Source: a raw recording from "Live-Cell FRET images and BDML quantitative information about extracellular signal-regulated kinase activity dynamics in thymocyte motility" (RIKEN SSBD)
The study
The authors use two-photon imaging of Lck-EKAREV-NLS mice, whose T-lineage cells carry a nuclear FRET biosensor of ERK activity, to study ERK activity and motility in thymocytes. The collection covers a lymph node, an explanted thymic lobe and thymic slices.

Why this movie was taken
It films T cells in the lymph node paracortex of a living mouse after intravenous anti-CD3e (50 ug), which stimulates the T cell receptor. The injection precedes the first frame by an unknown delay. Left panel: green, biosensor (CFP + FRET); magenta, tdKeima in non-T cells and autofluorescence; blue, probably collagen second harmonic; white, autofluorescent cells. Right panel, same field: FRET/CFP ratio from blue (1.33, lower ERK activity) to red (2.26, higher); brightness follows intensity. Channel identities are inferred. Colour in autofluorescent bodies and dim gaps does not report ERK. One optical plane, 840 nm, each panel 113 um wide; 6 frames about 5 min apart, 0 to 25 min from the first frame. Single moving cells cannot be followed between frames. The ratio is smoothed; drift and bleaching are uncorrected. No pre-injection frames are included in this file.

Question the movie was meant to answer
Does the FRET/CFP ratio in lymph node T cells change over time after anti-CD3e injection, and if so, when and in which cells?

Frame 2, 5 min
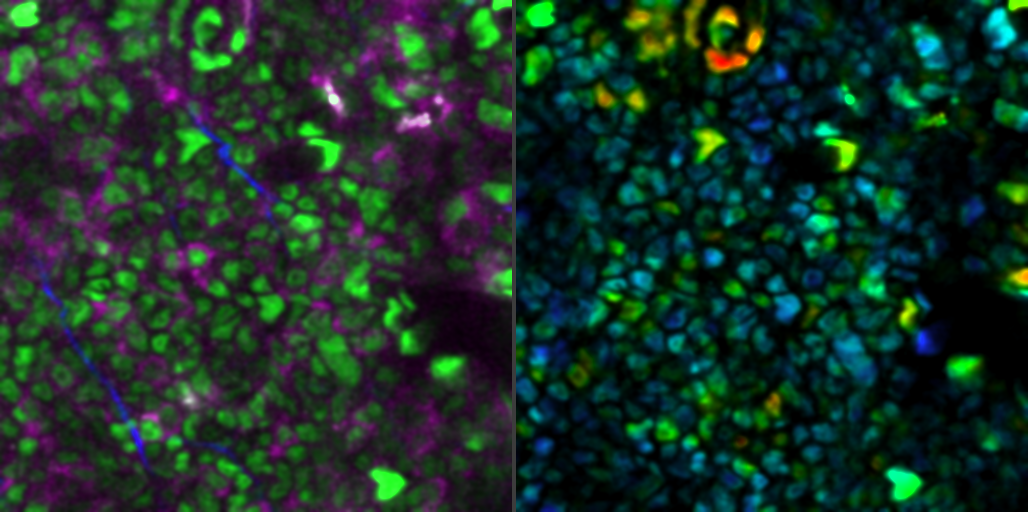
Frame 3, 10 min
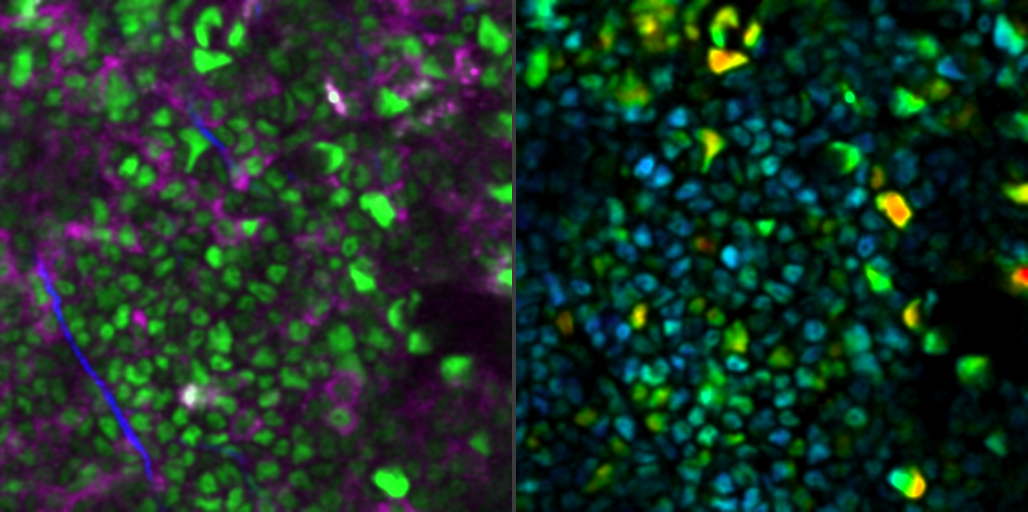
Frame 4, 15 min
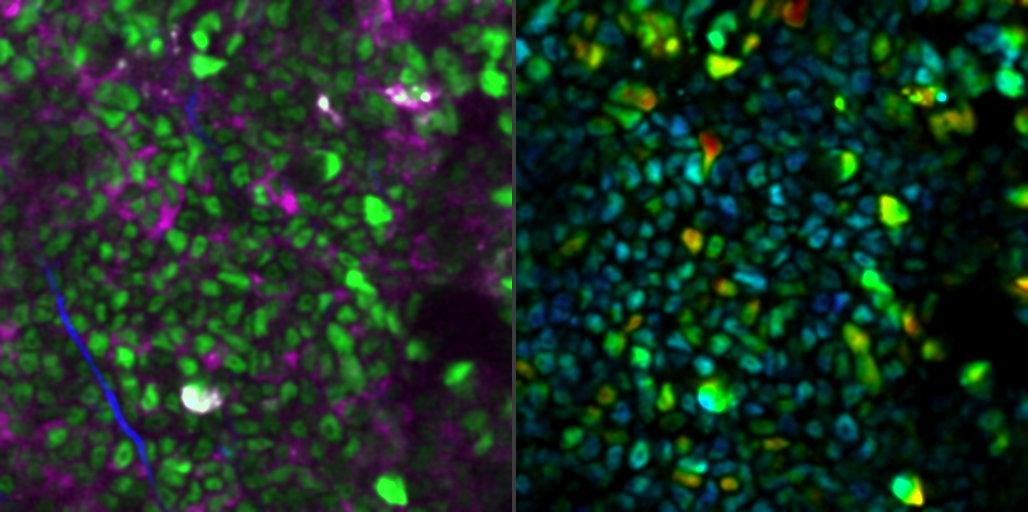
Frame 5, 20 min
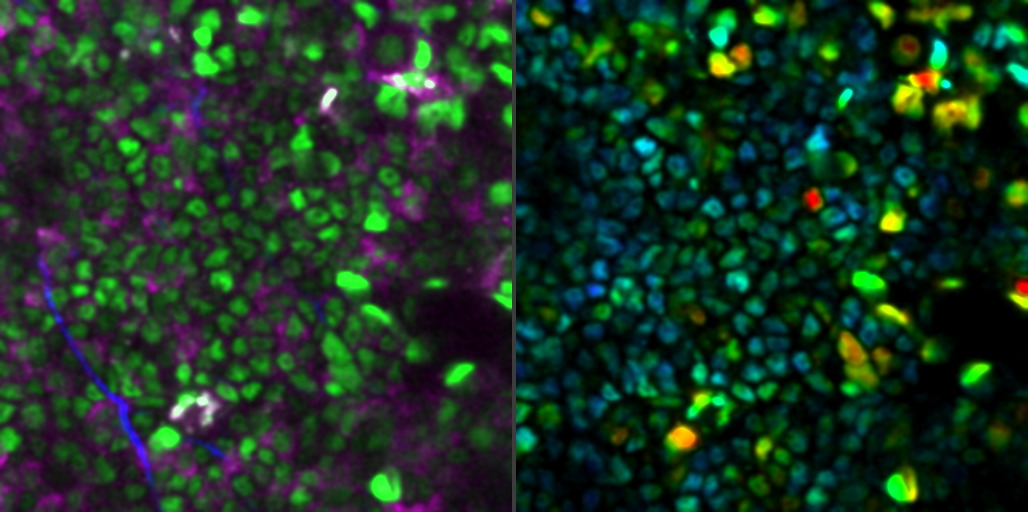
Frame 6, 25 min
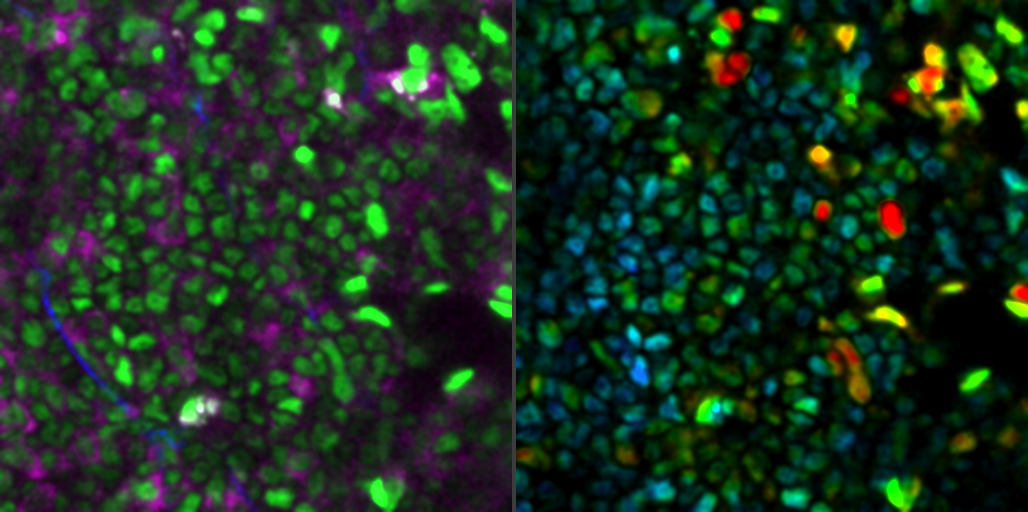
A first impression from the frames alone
Large, high-ERK cells gather around an autofluorescent, probably phagocytic cell. Seen: at 0-10 min this site has small beaded autofluorescence and few bright cells. By 15 min the body is larger with dim biosensor cells beside it. At 20 and 25 min several bright, enlarged, notched profiles with high ratios press against it. Their nuclei look clearly wider than ordinary T-cell nuclei. Known: Fc-receptor-bearing phagocytes and dendritic cells can present antibody in crosslinked form, which stimulates T cells more strongly than soluble antibody. Inference: this could be a local site where anti-CD3e is crosslinked and T cells stop, cluster and signal strongly. Focal shift onto a pre-existing cluster is the main alternative, and autofluorescence could bias the ratio in touching pixels.

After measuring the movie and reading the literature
Late bright cluster: gathering or drift, unresolved
Several large, bright cells with high ERK-sensor readings appear beside one autofluorescent cell late in the movie, but one optical plane every five minutes cannot show whether they gathered there, or were activated there, rather than coming into view.

The tests this finding needs cannot be run: there is no z-stack, no faster sampling, no label for T cell, phagocyte or antibody, and no control movie. A single plane, sampled every 5 min and smoothed, could itself produce the cluster.

Seen. After anti-CD3e, 5 large bright biosensor segments lie within 8 um of one autofluorescent body in frames 5 and 6, against 0 in frame 4. Random-point P is 0.012-0.020, for a site chosen after looking. Of 42 autofluorescent-object tests, 3 fell below 0.05, two of them this site. Some segments are parts of one notched profile, so separate cells number about 4-5. Cluster ratios are 1.97-1.99 against 1.85 for other large bright segments (P 0.04 and 0.10). Much of the striking contrast is therefore between large bright cells anywhere and ordinary nuclei (1.61-1.65). Large bright segments were not new: 28 were present at 0 min with the same typical size, so size is not a response.

Arrival or unveiling? One profile supports unveiling: already at ratio 1.94 in frame 4, it brightened 1.5-fold by frame 5 with ratio 1.98. But it did not sharpen. A red-texture correlation that first suggested a replaced plane failed once the autofluorescent body was masked, rising only gradually from 0.36 to 0.66. A remote bright cell stayed in focus. One profile beside the body went from 1.61 to 2.06 at constant brightness and nearly the same position between 20 and 25 min, which focus alone does not explain if it is one cell. A remote fixed-position cell also rose, 1.58 to 1.82, so rising in place is not peculiar to this site.

Antibody crosslinking is untested. Small nuclei in this quadrant rose more than the field (1.54 to 1.80 versus 1.54 to 1.65), which favours something regional, but without a gradient towards the large bright cells. Autofluorescence was excluded from the segment ratios; touching pixels remain suspect.

Source. PMC6277225 reports the field-wide ratio rise; the passages read do not mention a cluster. Fc-receptor crosslinking by anti-CD3 is known. Only a local cluster at one body would be new.

Verdict (inference): local displacement into the plane remains the leading reading at about 45%, not shown; unspecific cell movement about 35%; antibody niche about 10%; bleed or other about 10%. 'Artefact' is the leading category, not a proven one.

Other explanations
Real movement of the AF cell and/or bright cells into contact, with no antibody-specific cause: about 35%. For: points (1)-(4) against displacement; T-zone cells move (established knowledge); AF body changes shape. Against: no tracks. All 7 frame-5 segments have some frame-4 segment within 4 um, but the field is so dense that this tests nothing either way (inference).

Local crosslinking of anti-CD3e on an Fc-receptor-bearing phagocyte, arresting and activating T cells: about 10%. For: late appearance; ratio modestly above other large cells (P 0.04, 0.10); 1 profile rising 1.61 to 2.06; small nuclei in this quadrant rose 1.54 to 1.80 versus 1.54 to 1.65 field-wide. Against: 1 site; the quadrant rise is not graded by distance to large bright cells (1.76 within 7 um, n=5; 1.79 beyond, n=11); a remote fixed-position bright cell also rose, 1.58 to 1.82. No label or control tests it.

Autofluorescence bleed or other unresolved causes: about 10%. AF-adjacent pixels were excluded and the ratio is still 1.94-1.95 at 3-5 um, but touching pixels reach 2.14 and the central profile over the body (2.21, red 143) is not trustworthy.

Compatible with any of these: some large cells may be vascular, perivascular or stromal rather than T cells. Crescents wrap vessel-like holes. The paper found EKAREV limited to CD3+ cells among lymphocytes, which did not test stroma. Activation blasts are excluded on timing (established knowledge) and by equal-sized nuclei at 0 min.

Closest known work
PMC6277225 (opened, passages): nearest paper. Same mouse, injection and field-wide ratio rise. Left as new, if real: only a local cluster at 1 autofluorescent body, with no tested cause.
PMC10435756 (opened, passages): its introduction states that T-cell activation by anti-CD3 depends on Fc binding to Fc receptors on accessory cells, which crosslinks CD3/TCR. Same proposed mechanism; no lymph-node ERK imaging in the passages read.
PMC6743022 (opened, passages): intravital lymph nodes, T-cell arrest and occasional clusters at 72 h of LCMV infection; different stimulus and timescale, no ERK sensor in the passages read.
Ten searches returned no report of anti-CD3 T-cell clusters at phagocytes with ERK imaging; they match only titles and abstracts of open papers.

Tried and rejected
- Red-texture correlation as proof of a plane change: looked strong, rejected when AF was masked.
- Other AF objects as clean negatives: rejected; one had P=0.016 at 0 min and the lower body P=0.046-0.062 in frame 3.
- Tracing cluster members back by nearest segment: uninformative in a dense field.
- Brightness threshold 150 instead of 130: same late rise (7 and 6 segments, against 1-2 in frames 1-4).
- Whole-field shift and sharpness: no large global drift or focus loss.
- AF bleed as the only cause: not supported by AF-excluded pixels.
- Bleaching or ratio drift cannot be separated from a true ERK rise here.

